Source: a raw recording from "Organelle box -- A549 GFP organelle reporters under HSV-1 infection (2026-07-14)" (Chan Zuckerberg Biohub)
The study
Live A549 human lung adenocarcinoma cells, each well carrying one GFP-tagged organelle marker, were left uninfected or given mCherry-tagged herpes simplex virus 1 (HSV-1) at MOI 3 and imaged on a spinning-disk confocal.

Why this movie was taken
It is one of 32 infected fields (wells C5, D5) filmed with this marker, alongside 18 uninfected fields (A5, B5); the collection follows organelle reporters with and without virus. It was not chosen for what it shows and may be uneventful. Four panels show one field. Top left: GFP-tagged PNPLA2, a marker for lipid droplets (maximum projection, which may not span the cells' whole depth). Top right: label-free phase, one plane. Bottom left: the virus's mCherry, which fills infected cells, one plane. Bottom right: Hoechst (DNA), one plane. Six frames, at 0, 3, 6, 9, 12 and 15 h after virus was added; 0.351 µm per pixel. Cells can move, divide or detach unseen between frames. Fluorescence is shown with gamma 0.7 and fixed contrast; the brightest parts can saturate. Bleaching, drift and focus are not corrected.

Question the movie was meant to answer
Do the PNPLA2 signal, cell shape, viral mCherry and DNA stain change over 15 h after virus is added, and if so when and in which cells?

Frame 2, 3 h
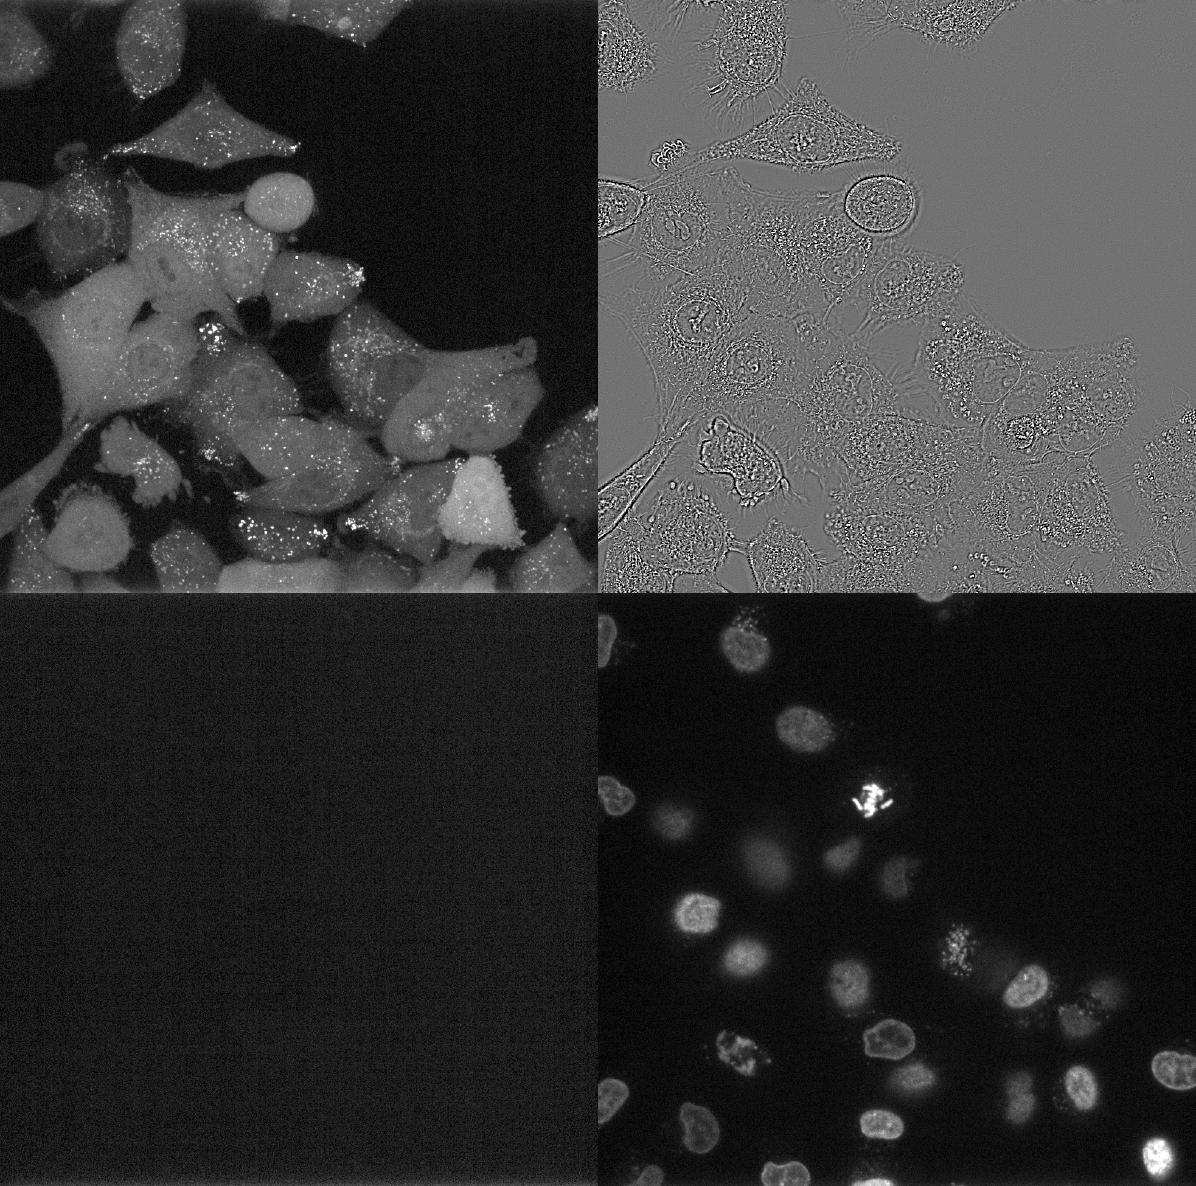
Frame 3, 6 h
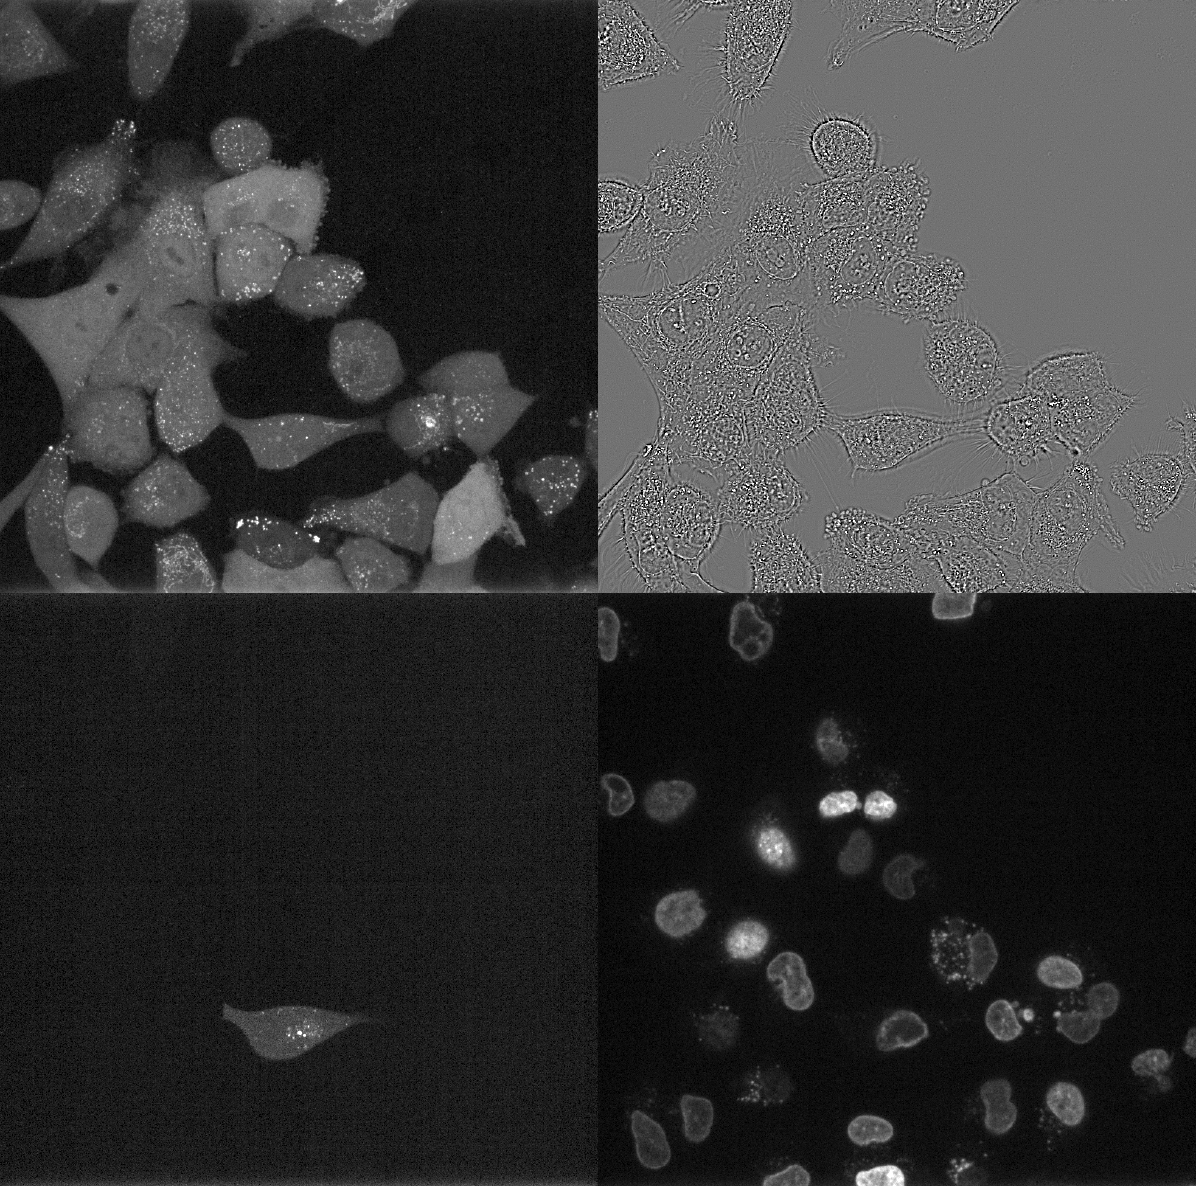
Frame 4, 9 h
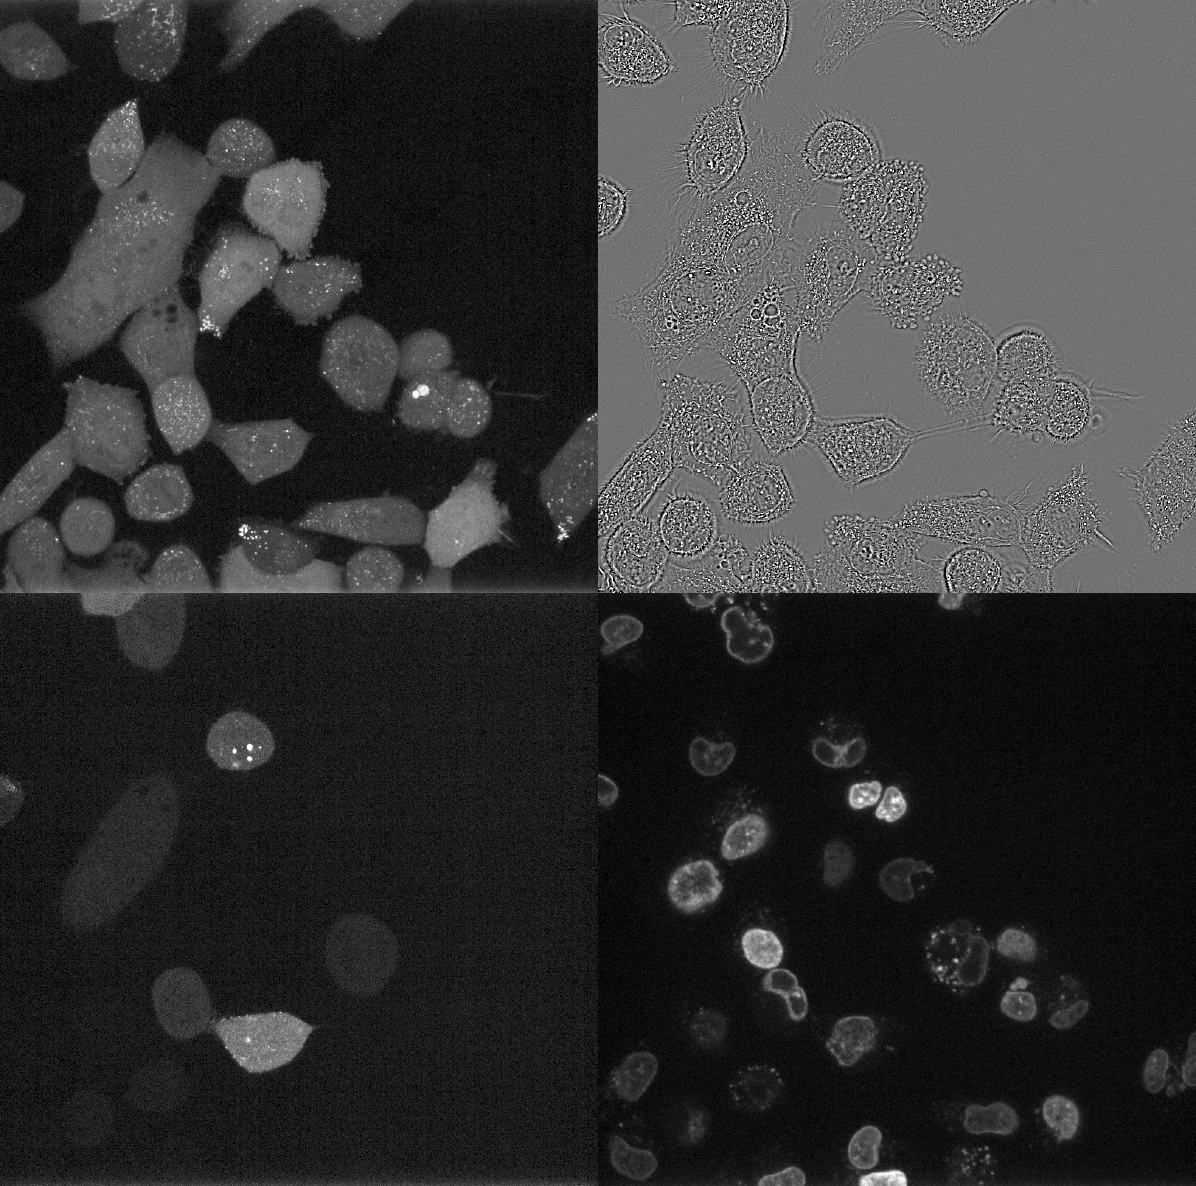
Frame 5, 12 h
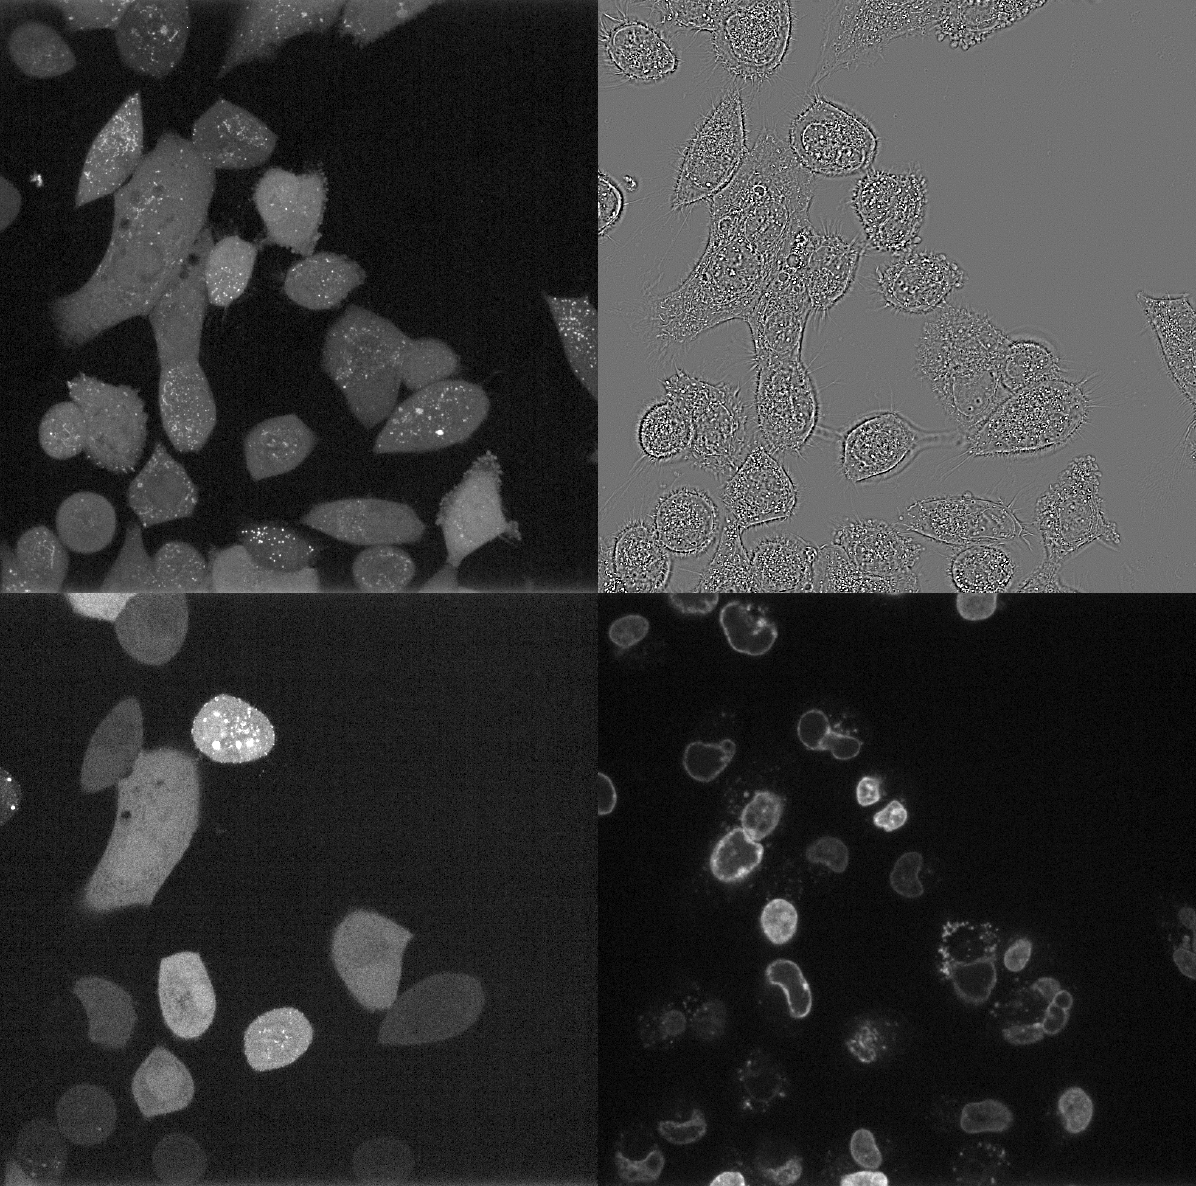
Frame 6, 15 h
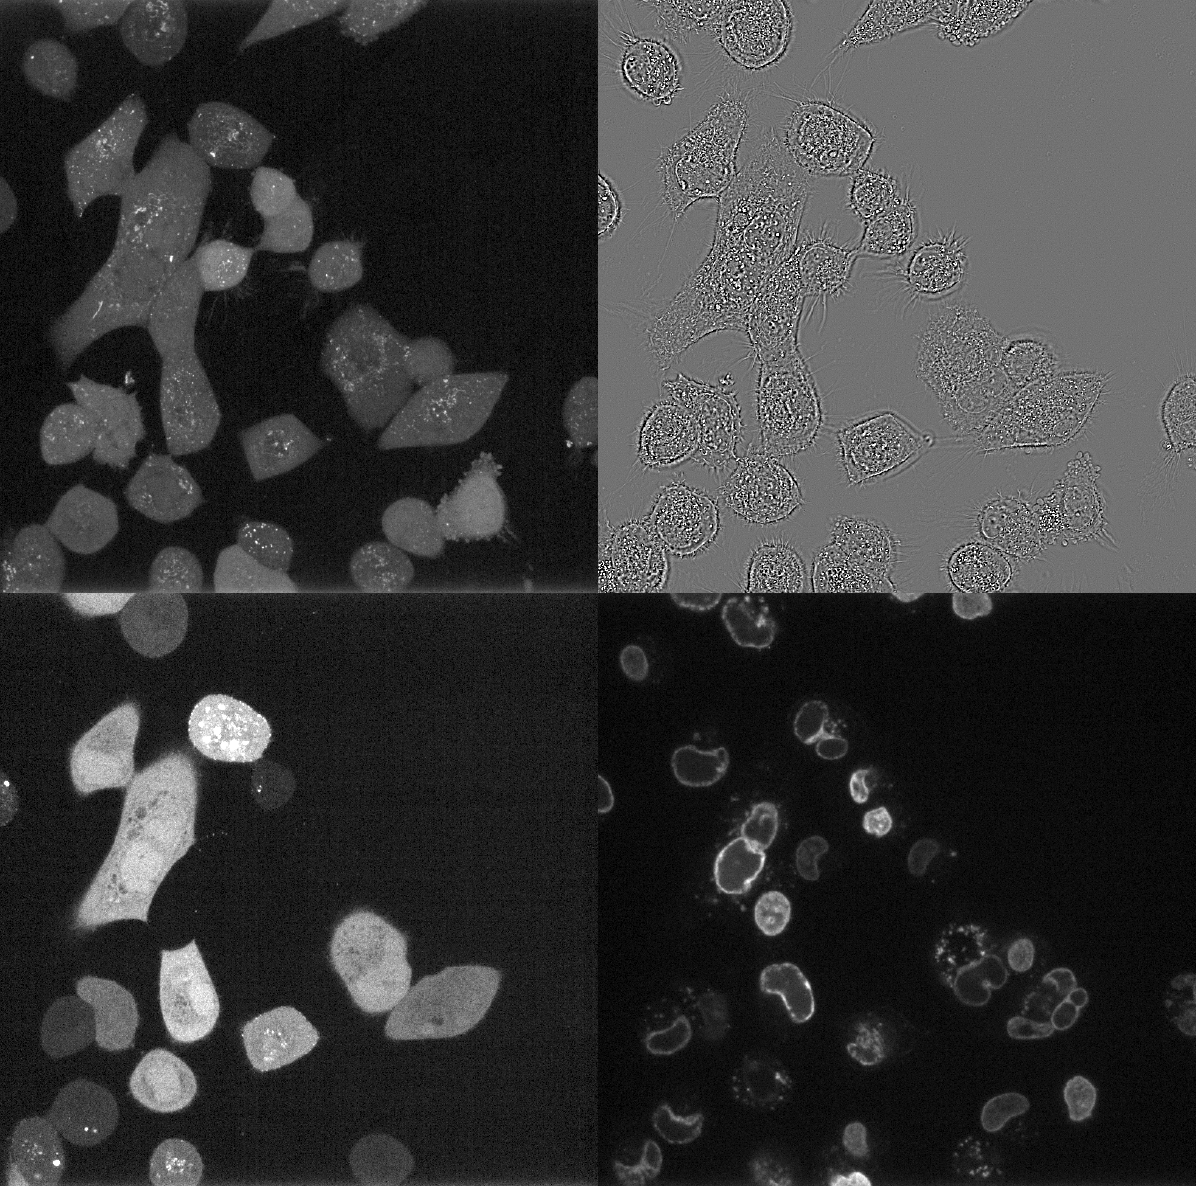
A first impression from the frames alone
Probable virus-driven fusion of two flat neighbours before strong reporter expression. Seen: two flat cells separated by a seam and partial gap at 6 h are replaced at 9 h by one large outline with two nuclei and faint, even mCherry. The outline persists to 15 h, its mCherry rises uniformly, and both nuclei become rim-bright. Known: HSV-1 glycoproteins can fuse cells, although many strains give little syncytium formation. Inference: fusion happened while mCherry was still very faint, so shared cytoplasm may have brought a second nucleus into step with infection. Overlap at the seam is the main alternative.

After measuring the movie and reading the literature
Infected neighbours merge into one two-nucleus cell
In lung cells given herpes virus, two separate flat neighbours became one cell with two nuclei that filled with the virus's red marker; five such mergers were counted in four infected fields and none in two uninfected fields, too few to prove that the virus caused them.

The cause comes first because it is untested. Five mergers were counted in four infected fields (main 2, C_5_10 2, D_5_7 1, C_5_1 0) and none in two uninfected fields. This leans towards a viral effect but does not establish one: zero in two controls would occur with probability 0.08 at the infected rate, and leaving out the prompting field gives 2 of 3 against 0 of 2. No blocker, membrane image or strain identity is available.

What is seen is firmer. Two flat cells begin with one nucleus each, a phase border and a GFP step of about 400 to 250. From 9 to 15 h one outline holds both nuclei, and mCherry runs nearly evenly across them: 54/48, 367/333, 705/649, with a largest local step of 1.20-1.35-fold. A third neighbour pressed against them at 6 h stays separate and unlabelled. Fusion is the best explanation for this pair.

Could the data format produce it? GFP is a maximum projection, so overlap could hide a seam there. mCherry and Hoechst are single planes and not averaged, so they resist this, but a tilted contact outside that plane is possible. Three-hour sampling hides the act of merging. Gamma was inverted before measuring.

The strongest repeats are in C_5_10, in the other well. A dim and a bright cell become one outline at 6-9 h, and a nucleus carrying a micronucleus enters a neighbour's outline. D_5_7 has one at the frame edge with an unlabelled third nucleus beside it.

Several measurements cut the other way. Unfused contacts can look almost as even: automated pairs go down to 1.29-fold at 12 h and 1.17 at 15 h, against 1.13-1.53 for called fusions, and that search recovered none of the five events. My 16 of 16 contact comparison was hand-picked. In C_5_10 the merged GFP equals the dim partner, not a weighted mean, and mCherry is uneven at some times. GFP also converges late in the unfused neighbour. Three uninfected look-alikes were followed: one kept its border (GFP ratio 1.49 to 1.33), one separated, and one bright cell stayed distinct and then divided.

Timing is 3-9 h for this pair; the GFP match at 6 h is suggestive only. Bringing the second nucleus into step is weak: at 9 h its rim ratio, 1.35, equals that of the unfused neighbour, 1.34, and they part only from 12 h. At MOI 3 it may have been infected independently.

HSV-1 cell fusion is known. The nearest paper opened, PMC5962101, calls it rare in HSV-1 infections and induces it with a drug in fixed Vero cells. What remains new is live following of a few A549 pairs. Practically, some "cells" in these fields may be fused pairs.

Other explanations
1. Overlap or tight contact, about 8%. For: GFP is a maximum projection; a seam remains at 6 h; unfused contacts can be nearly even (down to 1.17-fold); D_5_7 shows overlap of a labelled and an unlabelled cell. Against: single-plane mCherry, one outline for three frames. The uninfected close pair in A_5_8 (250,510) separates again by the next frame.
2. Binucleate parent or failed division, about 1-2%: two interphase cells with different GFP at 0 h.
3. Mistracking across 3 h, about 2-3%: nuclear positions, U's two-bar nucleolus and T persist.
4. Fusion unrelated to virus: not excluded, about 30% given fusion. 0 of 2 uninfected fields show it, but no blocker or larger control count is available.
5. Lobed nuclei: not for L/U, followed from separate cells. Applies to C_5_1, lobed early and not counted, and complicates main event 2.
6. GFP convergence without mixing: real. L/T stays 1.24-1.33 from 0 to 9 h, then falls to 1.09 and 0.93 at 12 and 15 h although T never fused (from a check values); an uninfected pair drifts 1.49 to 1.33 with its border still there.

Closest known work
Nearest opened: PMC5962101 (passages). It says cell fusion rarely occurs in HSV-1 infections, that mutations in gB, gK, UL20 or UL24 give syncytia, and that salubrinal induces them with wild-type KOS or 17, scored in fixed Vero cells at 12-18 h. Same: HSV-1 fusion of neighbours. Left as new: individual A549 pairs followed live, without that drug being reported, mostly pairwise, seen between 3 and 12 h. The strain here is unknown, so a syncytial strain would make it ordinary.
PMC10892784 (passages): ANG forms syncytia; gB, gD, gH/gL suffice; high-MOI fusion from without. Differs: virus-free reporter assay, another strain.
PMC7948757 (passages): live HSV-1 reporter with early signal at 2-3 h; the passages found do not mention syncytia.
Abstracts only: PMC1779275 and PMC3003269 (fusion from without by ANG path); PMC9262197 (organelle remodelling).

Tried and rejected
Tests that cannot be run here: membrane boundary in a z-stack, fusion blocker, two-colour mixing, strain identity, sampling faster than 3 h, and all 32 infected and 18 uninfected fields (five others opened at most).
Tests run that limit the claim:
- Evenness of mCherry against automated unfused contacts: ranges overlap, and the search recovered none of the five called events.
- GFP convergence as a clock: rejected, since unfused L/T also converges late.
- Hoechst rim/core: weak at 9 h, where unfused T equals U; 0-3 h not used because of focus.
- Single-point mCherry readings in fused pairs: main L/U 56/12 at 9 h, C_5_10a 389/47 at 15 h, C_5_10b 167/346 at 12 h; some of these hand points fall at edges or near overlapping cells, and not every one was checked. One unfused pair reached 590/581 at 15 h.
- Counting nuclear bodies per outline: rejected because of lobed nuclei.
Uninfected fields were examined at full size in four of seven frames each, three suspicious pairs in all seven. One script failed, rerun as a check.

